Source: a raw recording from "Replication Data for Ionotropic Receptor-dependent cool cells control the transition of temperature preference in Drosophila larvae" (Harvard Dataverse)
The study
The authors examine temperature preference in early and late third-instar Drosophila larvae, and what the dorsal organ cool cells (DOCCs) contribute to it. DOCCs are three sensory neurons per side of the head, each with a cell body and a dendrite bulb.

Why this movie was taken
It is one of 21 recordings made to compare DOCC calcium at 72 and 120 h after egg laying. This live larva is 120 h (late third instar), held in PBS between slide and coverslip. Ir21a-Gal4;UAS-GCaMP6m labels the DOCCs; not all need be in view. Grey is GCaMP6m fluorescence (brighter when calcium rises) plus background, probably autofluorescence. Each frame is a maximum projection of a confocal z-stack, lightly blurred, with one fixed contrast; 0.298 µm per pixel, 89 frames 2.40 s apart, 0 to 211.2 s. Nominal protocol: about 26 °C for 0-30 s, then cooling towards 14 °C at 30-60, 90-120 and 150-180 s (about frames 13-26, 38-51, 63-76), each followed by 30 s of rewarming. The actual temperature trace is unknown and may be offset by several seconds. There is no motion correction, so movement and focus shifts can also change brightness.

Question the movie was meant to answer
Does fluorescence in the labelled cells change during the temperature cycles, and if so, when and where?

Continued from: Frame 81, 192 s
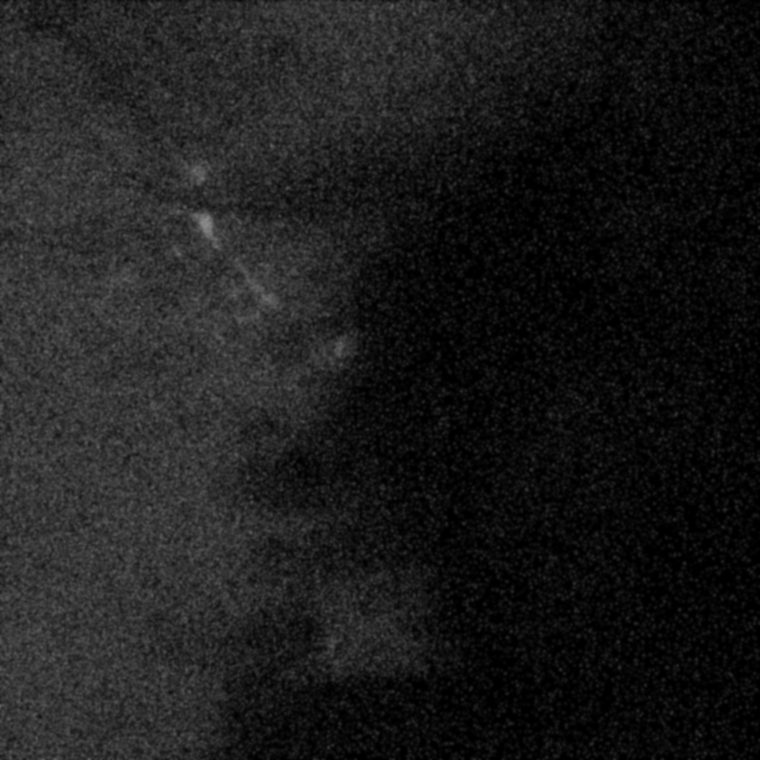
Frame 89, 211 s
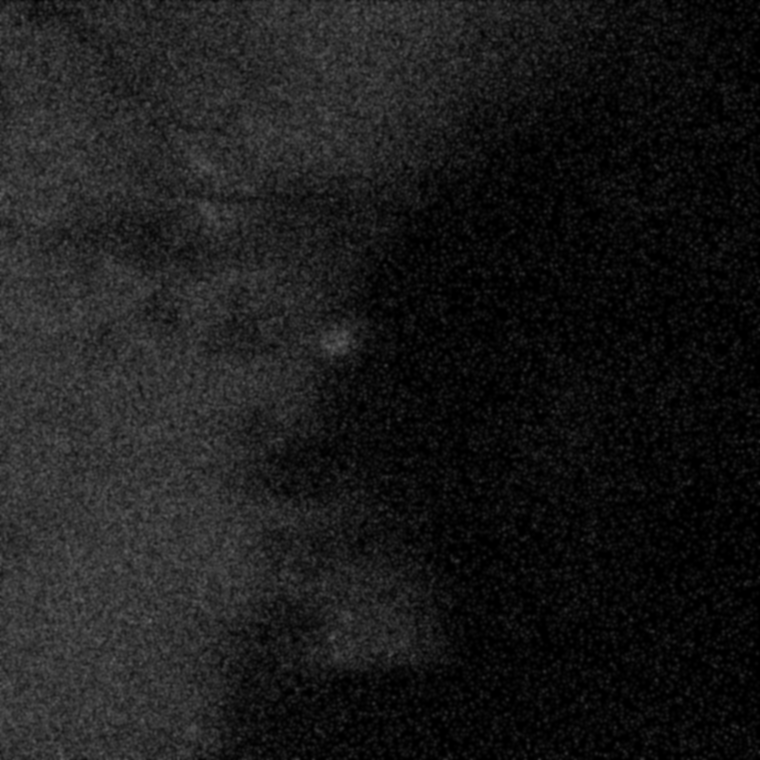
The cool cells finish their third return to rest, so each nominal cooling cycle has produced a reversible rise in calcium at this late third-instar age. GCaMP6m falls quickly in the third cell body between 192 and 199 s, and the first cell dims with it. Both then linger barely above background to 211 s with no new rise, as expected if cold-activated influx has stopped and residual calcium is being cleared. The indicator's slow release and remaining focus changes may also shape this tail.

The third cell's distal dendrite and tip stay discernible at 194 s while its body dims, and are lost by 199 s. This weakens the distal-first clearance I favoured at 192 s; defocus probably caused part of the bulb's earlier dimming.

The edge patch looks faintly ring-like at 199 s and becomes more compact and brighter by 211 s, although the cell bodies stay low. It is probably autofluorescent cuticle or other surface tissue moving through focus, though a separate sensory-ending signal cannot be excluded.

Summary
The dorsal organ cool cells turn cooling into calcium entry. In other work, Ir21a, Ir25a and Ir93a are required for this response [PMC4851551, PMC5052030]. GCaMP6m reports it here in three cell bodies, probably the full trio of one side and all visible from the start: the brightest cell and a dimmer neighbour that fire together, and a third, more anterior cell that fires later. This fits the two A-type cells and one slower B-type cell described elsewhere [PMC11459462].

The cells rested until about 29 s. Calcium jumped between 29 and 31 s in the early pair, with their axons and dendrites, and in the third cell by 41–43 s. The response held as the head moved, then decayed mainly from 70 to 77 s, reaching near rest by 86 s. A second response began by 98 s, held to 115 s and faded mostly from 122 to 137 s. A third began by 163 s, held to about 180 s and fell mainly from 182 to 194 s. The cells then stayed low to 211 s. The plateaus suggest sustained drive during cooling, and the decays fit receptor closure and calcium clearance. The edge patch followed focus shifts rather than the neurons and is probably surface tissue.

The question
Yes: fluorescence changes in the labelled cells during all three nominal temperature cycles. Counting from 1, it rises at frames 13–14, 41–43 and 68–70 in the early pair (third cell by 18–19, 44 and 70), and falls mainly at frames 30–33, 52–58 and 77–82. The change is clearest in two cell bodies, weaker in the neighbour, and also visible in axons, dendrites and the third cell's probable bulb. Frames 1, 17, 29, 60 and 89 show rest, response, slow decline and return.

The movie answers clearly whether and where cell bodies respond, and fairly well when. The temperature trace is unknown, but background brightness steps at about 29, 58–60, 89–91, 118–120, 149–151 and 180 s, probably from thermal focus shifts, suggest that the cycle kept to its schedule. Movement, focus and display saturation still prevent reliable amplitudes or bulb timing. One larva cannot address age.

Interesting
1. Responses shorten: the first cell stays above half-maximum for about 43, 31 and 24 s, with later onsets (about 0, 8 and 12 s after nominal cooling) and earlier falls. Three other recordings under this protocol, from larvae of both ages, show a similar growing delay in onset, so this is not peculiar to this animal. Rewarming that overshoots, shallower cooling, or adaptation could cause it. I am confident of the narrowing, not its cause. Log temperature beside the larva and repeat identical cycles with longer rests.

2. The third cell switches on last in all three cycles and falls last in all three, only narrowly in the first (about 1, 4 and 5 s). It is probably the B-type cell, with a colder threshold or slower clearance; confidence is moderate, because its first onset is blurred by movement and the first cell saturates. Track each cell with a calcium-independent red marker, unsaturated, during slow temperature ramps.

3. The early pair rests lower after each cycle than at the start: the neighbour falls to about 40% of its initial signal or less. Its cooling peaks stay within about 15%, so bleaching alone cannot explain it. Rewarming may suppress calcium below its initial rest, or the cells may have been partly active at the start; defocus may add. A lower starting point could also help delay the later onsets. Confidence is moderate. Compare with constant-temperature imaging, a ratiometric indicator, and Ir21a mutants.

